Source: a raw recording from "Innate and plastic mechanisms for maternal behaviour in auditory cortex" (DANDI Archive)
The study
Mouse pups away from the nest emit ultrasonic distress calls, and virgin females can learn to retrieve them while co-housed with a mother and litter. The authors image auditory cortex of female mice during tones, pup calls and tempo-morphed calls, to ask how much of the sensitivity to calls is innate and how experience and oxytocin shape it.

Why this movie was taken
It is one of many recordings collected to compare cortical responses across sounds and stages of experience; it was not chosen for what it shows and may be uneventful. NV58 (C57BL/6) was a pup-naive virgin at baseline, before co-housing. In vivo two-photon imaging of a calcium indicator (type not recorded) in excitatory neurons; a cell brightens as calcium rises with firing. Prototypical calls (most common interval between syllables) and non-prototypical calls were played; the session name suggests j8a and j5a (prototypical) and j1a (non-prototypical). Sound times are not stored, so no change can be tied to a call. One grey panel, 232 frames, about 0.26 s apart, 0-59.14 s of clip time, cut from a longer recording (raw frames 117-350 of 1220). Running mean of 3 frames (0.8 s) and light smoothing blur fast changes; contrast is fixed; motion and bleaching are uncorrected. Scale not recorded; the picture may be rotated or mirrored.

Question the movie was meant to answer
Which cells, if any, change brightness while pup calls are played to a pup-naive female, when, and for how long?

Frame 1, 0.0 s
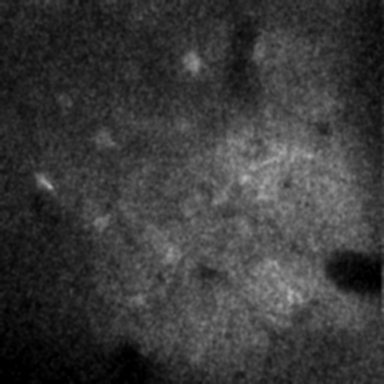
The tissue is auditory cortex of a virgin female, awake or not we are not told, where excitatory neurons carry a calcium indicator. When such a neuron fires, voltage-gated channels admit calcium, the indicator brightens within a fraction of a second, and pumps and buffers bring it back down over roughly a second or more, so brightness is a slow, summed report of spiking. In other work, cortical responses to natural sounds can be sparse and differ even between neighbouring neurons (PMC5830453). The recording asks which neurons a pup-naive female already engages when calls with typical or atypical syllable spacing are played, before she has lived with pups.

At the start, most of the signal comes from neuropil, the felt of dendrites and axons, which forms a diffuse glow with a few thin, probably dendritic, processes running through it. Only a handful of cell bodies stand out: one compact, bright soma beside an elongated dark gap, and several dimmer ones. A short, very bright streak is probably a process or a cell cut obliquely. The dark gaps, including a large oval one, are probably blood vessels or their shadows, since plasma and blood cells lack indicator. One frame cannot separate firing from high resting calcium or strong expression, so this is only the baseline for comparison.

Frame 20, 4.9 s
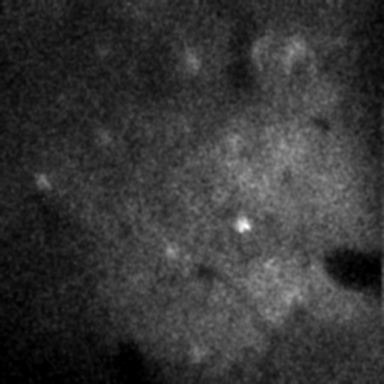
One neuron near the centre of the field has fired, probably in a burst. Its soma was indistinguishable from the neuropil at first, rose faintly around 2.6 s, sank back by 3.3 s, then brightened strongly by 4.1 s and is now the brightest cell in view. A weak rise followed by a much larger one suggests a few spikes and then a denser train, with calcium entering faster than pumps could clear it. The surrounding neuropil did not rise with it, so this looks like sparse, single-cell activity rather than a population response; whether a call drove it cannot be known.

The other changes are less secure. By 4.9 s the soma beside the elongated gap and several cells on the same side have dimmed, while a patch across that gap has brightened. The vessel outlines shifted slightly at the same time, so brain movement through the focal plane probably explains much of this, and the thin processes' earlier fading too. The central neuron brightened before that shift was apparent, which favours real firing.

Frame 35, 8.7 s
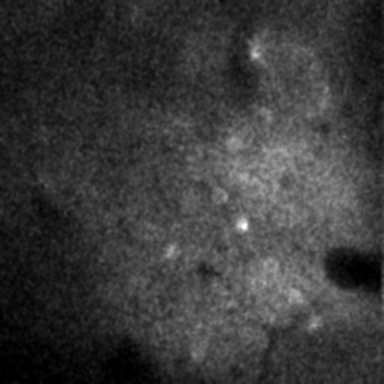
The central neuron keeps its calcium high for several seconds, so it probably fired repeatedly rather than in the single burst suggested earlier. Its soma stays bright through 5.6 s, climbs to a peak near 6.7 s, then fades to a smaller bright core by 8.7 s, still well above its start. The late rise suggests calcium from new spikes added to what had not yet been cleared; the decline fits spiking slowing while pumps extrude calcium. A slowly decaying indicator could lengthen that tail, but would not by itself explain the second climb.

Around 7.4 s, a ring-shaped soma near this neuron, another across the tissue below it and a spot beside the elongated gap become visible and persist. The ring is probably indicator-filled cytoplasm around a darker nucleus. They could be weakly active together, but the patch across the gap fades over the same period, so a focal shift is at least as likely. The neuropil is steady through the neuron's peak, but from about 8.4 s it begins to rise across the whole field, by roughly 7% at 8.7 s, while the central neuron is already declining.

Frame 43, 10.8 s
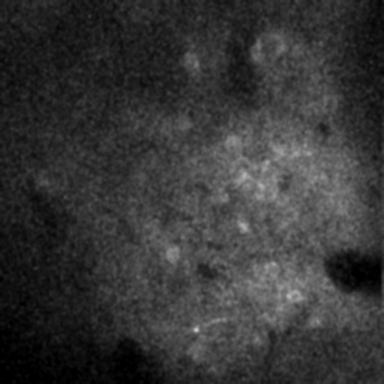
The neuropil across the whole field brightens briefly, so calcium probably rose in many dendrites and axons together. It climbs about 11% above its level before 8 s, peaking near 9.2 s, and is nearly back by 10.5 s. In mouse visual cortex, neuropil signal fluctuates coherently over at least 200 micrometres (PMC5519560), and shared input or arousal could act that way here. The texture of the tissue is preserved at the peak, which argues against a large focal jump, but a brief change in illumination is not excluded.

The central neuron does not join in. Its calcium falls steadily from about 7 s, leaving only a small, weak spot by 10.5-10.8 s, so its firing has probably slowed or stopped. About six seconds of elevated calcium fit a sustained train ending, with pumps and buffers clearing what remains.

A thin process in the tissue below it emerges at 9.7 s, is brightest just after 10 s and is weaker by 10.8 s, and a second, above the neuron, shows best at 10.0-10.5 s. These are probably dendrites, and calcium could have entered them briefly. However, the spot beside the elongated gap gives way to a large ring, the soma across the gap that stood out at the start returns, and the ring-shaped soma near the central neuron fades. Such exchanges suggest tissue moving through the focal plane, and weaken the earlier idea that those cells were active together.

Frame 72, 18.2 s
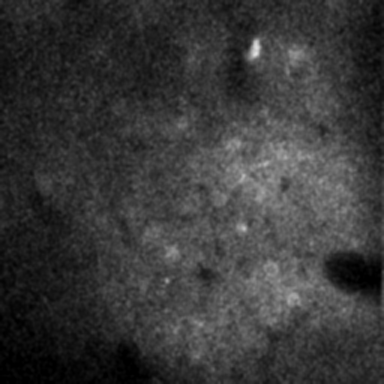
The central neuron has fired a second prolonged train. Its soma sinks almost into the neuropil by 12.0 s, is bright again by 13.3 s, stays so through 16.9 s, and is only a weak spot by 18.2 s. Holding calcium high for about four seconds probably takes repeated spikes, with pumps and buffers clearing it as firing slows. The neuropil shows no matching surge. A repeat bout suggests this cell is intermittently active, either spontaneously or in response to sound.

As it fades, a compact soma at the edge of the elongated gap brightens abruptly, from faint at 16.9 s to the brightest object by 18.2 s. It is not the soma that stood out at the start, which lay on the opposite side of the gap and is now lost in the background. Its neighbour, a soma-like body with a short process visible since 16.9 s, barely changes during that jump, which favours firing. However, the large ring there and the soma across the gap have faded since 10.8 s, so a shifting focal plane may contribute.

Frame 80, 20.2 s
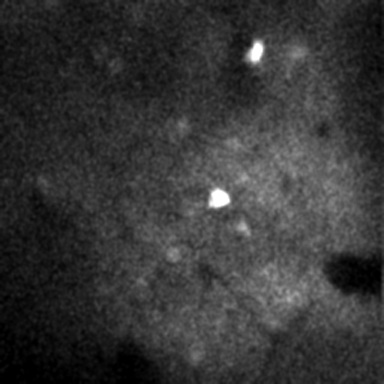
A second neuron near the centre of the field has fired strongly, probably in a dense burst. It lies beside the first central neuron, and its round soma is barely above the neuropil through 19.5 s, then outshines almost everything at 20.0 s. Such a rise within about half a second fits calcium rushing in through voltage-gated channels. It first shows a bright rim with a dimmer middle, probably cytoplasm around an indicator-poor nucleus, and by 20.2 s looks filled, perhaps because the display saturates.

The first central neuron probably fired briefly too: its soma, nearly cleared at 18.4 s, doubles in brightness by 19.5 s, just before its neighbour's burst, and is fading by 20.2 s. The soma at the elongated gap keeps its calcium high for two seconds and grows brighter and broader by 20.0 s. These overlaps could be shared input or coincidence.

Thin processes and ring-shaped somata fade, suggesting a focal shift that may enlarge the signals, but the neuropil shows no surge with the burst, and other neighbouring somata barely brighten.

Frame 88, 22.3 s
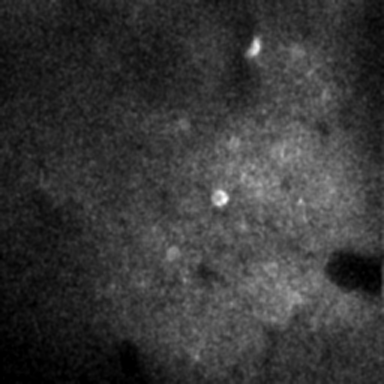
The second central neuron is clearing its calcium, so its dense burst has probably ended or slowed sharply. Its soma stays saturated through 20.5 s, shrinks from 21.0 s, and by 22.0-22.3 s is a ring with a dimmer middle, still well above the neuropil. The ring's return supports the earlier idea that the filled look came from display saturation: calcium signal in the cytoplasm again stands out from an indicator-poor nucleus. A fall over about two seconds fits pumps and buffers working without much new entry, unlike the first central neuron's long plateaus; that neuron's weak spot also fades into the neuropil.

The soma at the elongated gap dims over the same seconds, narrowing to a crescent. The parallel decline keeps shared input possible, but similar clearance after coincidental bursts would look alike, and slight tissue movement may have trimmed its outline. The dim ring-shaped soma below the central pair persists and the neuropil holds roughly steady, so a general loss of signal is unlikely.

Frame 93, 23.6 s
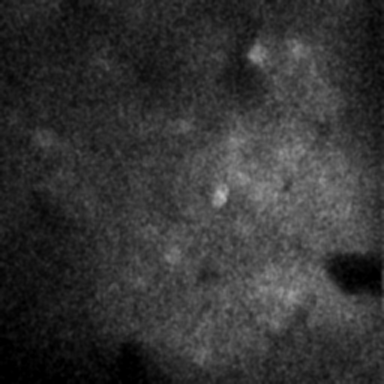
The second central neuron goes on clearing the calcium from its burst, but the tissue is now also moving through the focal plane, so its true rate of decay can no longer be read. Its soma dims and shrinks by 22.8 s, holds fairly steady to 23.3 s, then drops to a faint, elongated patch at 23.6 s. That last step comes as the large oval gap changes outline, fine processes vanish and the neuropil loses its texture, so probably a different level of the cell, perhaps blurred by motion, is being sampled.

The soma at the elongated gap turns from a bright crescent into a broader, dimmer patch, while its neighbour and a diffuse body on the far side of the field become clearer. This exchange weakens the case for shared input drawn from the two cells' parallel decline.

A spot with a thin process, probably dendritic, brightens at 22.5-22.8 s and is nearly gone by 23.3 s; brief calcium entry or passage through focus could explain it. No new somatic burst is evident.

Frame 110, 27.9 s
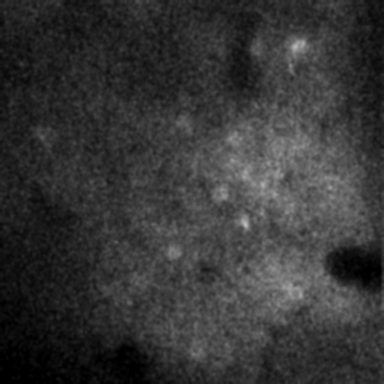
The compact first central neuron has fired again, a further bout beside the second central neuron. Its soma is faint at 25.1-25.6 s, bright by 26.4 s and strongest and broadest at 27.1 s; at 27.9 s it looks smaller but its signal is still about four-fifths of that peak, so calcium is still high and the bout may not be over. The nearest somata and the neuropil did not rise with it, which favours sparse firing, though the tissue moves through the focal plane near 27.4 s and may have altered its apparent size.

The second central neuron continues to clear calcium: its soma regains a ring shape by 24.3 s, then dims to a weak ring by 27.9 s. Its return supports blur or a brief focal shift at 23.6 s. The diffuse body on the far side of the field brightens from 25.9 s, peaks at 26.9 s and dims, which could be a brief calcium rise or passage through focus.

Beside the elongated gap, the edge soma fades while its neighbour and attached process, probably a dendrite, brighten by 25.1 s and persist. The neighbour may be firing, but the gap's changing outline makes a focal exchange equally plausible.

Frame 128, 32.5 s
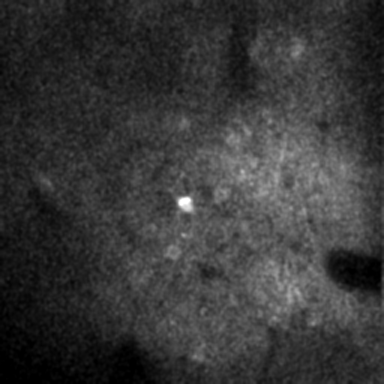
A third neuron near the centre of the field has fired, probably in a dense burst that filled it with calcium faster than pumps could remove it. Its soma was only a faint body at 29.4-30.2 s, sank again by 31.2 s, and by 32.5 s saturates the display. The second central neuron's weak ring and the ring-shaped soma below barely change, and the neuropil shows no surge, so firing fits better than focus. A small spot nearby may be its dendrite. Processes sharpen elsewhere, however, so a slight focal shift may add to the signal.

The first central neuron brightened again at 28.7 s and faded only through 30.2-31.0 s, so this bout, begun near 26.4 s, lasted about four seconds, much like its earlier plateaus. It has now merged into the neuropil. The neighbour beside the elongated gap also dims gradually and loses its process, from falling calcium or drift.

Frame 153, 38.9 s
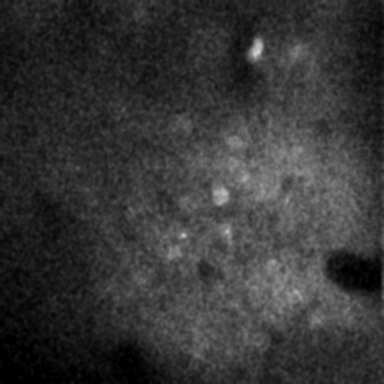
The third central neuron has stopped or sharply slowed its firing and is clearing calcium: its soma, saturated at 32.5 s, has lost half its signal by about 34 s and is only a faint body by 34.6-35.8 s. A single steep fall fits a burst followed by pumping and buffering, without the plateaus of the first central neuron. The spot below it fades with it but brightens again by itself at 37-39 s, which weakens the idea that it is this cell's dendrite.

The soma at the edge of the elongated gap shows a small, brief rise at 33.3 s, gone by 34.8 s, then climbs steeply from 35.8 s to a peak near 37.4 s and has dimmed by about a quarter at 38.9 s, while its neighbour barely changes, so it probably fired again. The second central neuron, nearly lost by 35.8 s, returns as a ring at 36.9 s, is brighter by 37.4 s and then holds level to 38.9 s, which suggests moderate, continuing spiking. The same pair was active around 20 s, also with the edge soma leading, which modestly revives shared input. The neuropil is also slightly raised, by about 6%, near 36 s as the edge soma starts to climb. However, another ring-shaped soma sharpens at 36.9 s and fine processes fade, so drifting focus may contribute to both.

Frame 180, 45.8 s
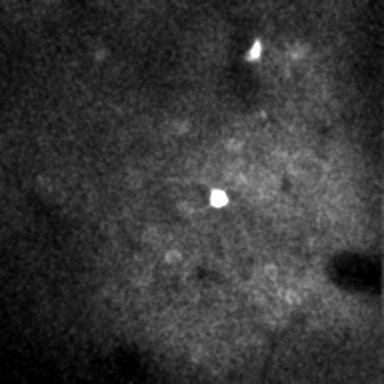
Several central neurons have fired within about two seconds of each other, the closest thing yet to group activity. A small tapered body, probably a pyramidal neuron not active before, appears from 38.7 s; the third central neuron fires again from 39.2 s and saturates by 39.9 s; the first central neuron brightens beside the tapered cell at 39.4-39.9 s; and the second rises from 40.4 s to a bright disc by 41.0 s. The third cell then clears over about five seconds, the two small ones by 42.5 s. The tissue shifts through focus at 39-40 s, which probably explains the second neuron's brief dip at 40.2 s, but such slow, separate declines fit calcium clearance better than focus. Shared input is plausible.

The second central neuron clears gradually through 44.5 s, then saturates again by 45.8 s in another dense burst. Thin processes run from its soma, probably dendrites; in other work, backpropagating spikes raise dendritic calcium. One was already faintly visible at 45.1 s, before the burst, so focus may reveal them as much as calcium does. Neighbouring central somata and neuropil show no rise with this burst.

The edge soma dims to a low near 41.7 s, just as the second neuron is bright, then rises strongly from 42.2 s and is saturated by 45.1 s, before that neuron's last burst. This mismatch weakens consistent shared input between those two.

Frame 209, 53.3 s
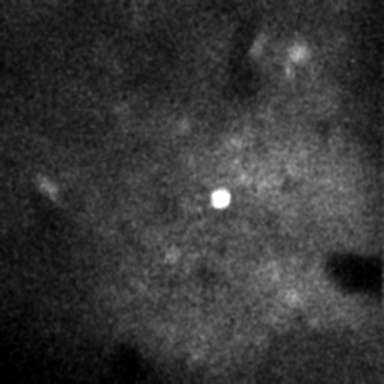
The second central neuron has cleared much of the calcium from its last burst and fired densely again. Its soma stays saturated or nearly so until about 48.6 s, dims steeply to 50 s, then levels off at a weak disc until 52.0 s and saturates again by 52.5 s. A bright plateau of almost three seconds suggests spiking continued well past its onset; the slow tail could be residual calcium or a few continuing spikes. The thin processes seen at 45.8 s are not clear with the new burst, perhaps because the focal plane has shifted or because calcium rose less in them.

The first central neuron fires once more as the larger one clears: it emerges at 48 s, peaks near 49.4 s, shows a smaller second rise at 51.7 s, and is gone by 53.3 s. The elongated streak on the far side of the field, bright at the start of the clip, returns by 51.7 s, then looks broader and dimmer, so firing and movement are both possible.

The edge soma holds its calcium high until 47.6 s, then halves by about 49.5 s and misses the final burst, further weakening consistent shared input. Its neighbour and attached process show at 46-48 s, fade, and return at 53.3 s as the gap's outline changes, which favours a focal exchange. The neuropil shows no surge.

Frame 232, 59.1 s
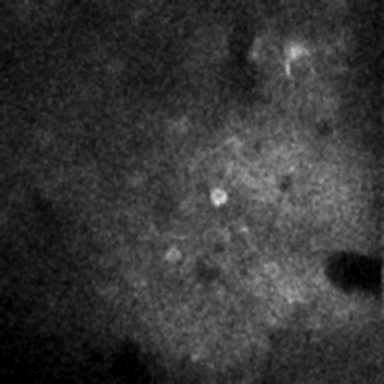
The second central neuron is clearing calcium from its last burst, with no new burst evident. Its soma still saturates the display at 54.3 s, shrinks and dims through 56.3 s, and is a ring around a darker, probably nuclear, middle by 59.1 s, still well above the neuropil. This takes longer than its clearance after 20 s or 47 s, so a larger calcium load or a few trailing spikes probably slowed it; saturation hides the true peak.

No other soma clearly fires. The elongated body on the far side fades by 54.3 s and is lost by about 56.3 s, from falling calcium or drift. The process beside the elongated gap fades by 57.1-58.1 s, then returns sharply at 59.1 s with its soma; calcium entry is possible, but its repeated reappearances favour focal movement.

Across this clip, a few neurons fired in separate bouts lasting seconds, some of them close together near 40 s, while the neuropil rose clearly only once, for about two seconds around 9 s and apart from any of the somatic bursts. Without sound times, call-driven and spontaneous activity cannot be separated.

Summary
Auditory cortex excitatory neurons admit calcium when they spike, and pumps and buffers then clear it, so indicator brightness is a slow record of firing. Here a few neurons near the centre of the field probably fired in separate bouts. The first kept calcium high at about 4-10 s, 13-17 s and 26-30 s, with shorter rises near 19.5, 40 and 49 s. The second burst at 20.0 s, was moderately active from 36.9 s, rose again by 41.0 s, and burst by 45.8 and 52.5 s; it was still clearing calcium at 59.1 s. The third burst at 32.5 s and again at 39.9 s, and a tapered neighbour brightened only around 39-42 s. A soma at the edge of the elongated gap, distinct from the one across the gap that was bright at the start, was active at about 18-22, 36-40 and 43-49 s. The neuropil stayed roughly steady except for one brief, field-wide rise of about 11% near 9.2 s. Tissue moving through focus explains many other changes.

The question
Partly. The movie shows which cells changed and roughly for how long, but not whether calls drove them. The clearest is the second central neuron: bright at 20.0-22.3 s, raised at 37-39 s, bright at 41-43 s, saturated or nearly so at 45.8-48.6 s and 52.5-55 s, and still a bright ring at 59.1 s. The first central neuron's plateaus lasted about 4-6 s, its shorter events one to three; the third neuron's bursts lost half their signal within about two seconds of the peak. The gap-edge soma stayed bright for four to six seconds at a time but is less secure because focus shifts there. Without sound times, call-driven and spontaneous firing cannot be separated, nor can typical and atypical calls be compared. Most of these cells also brighten in two other recordings of the same field, one of them with pure tones, so their activity is not specific to this set of calls.

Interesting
First, the second central neuron was quiet between about 28 and 36 s, then rose repeatedly, its last two bursts about 7 s apart. This could reflect sound-paced input, a changing cortical state or chance. I am confident of recurrence, but not of rhythm. Aligning the full recording with the stimulus log and comparing silent periods would test this.

Second, the tapered cell and the third, first and second neurons rose in turn within about two seconds near 39-41 s. The first three also rise within about a second of one another near 44 s in another recording of the same field, with typical calls, which supports shared input, although the first often fires alone. I am moderately confident, because focus shifted as they rose here. Comparing their coincidences with shuffled traces over the full recordings, after motion correction, would test it.

Third, the neuropil rise near 9 s came as the first central neuron was already declining, so the felt of dendrites and axons probably carried activity not seen in these somata, perhaps shared input or a change in arousal. Similar brief rises occur in other recordings of this animal, with calls and with tones. My confidence is low in the cause, because illumination or focus could mimic it. Recording pupil and movement, with a calcium-insensitive reference dye, would test it.

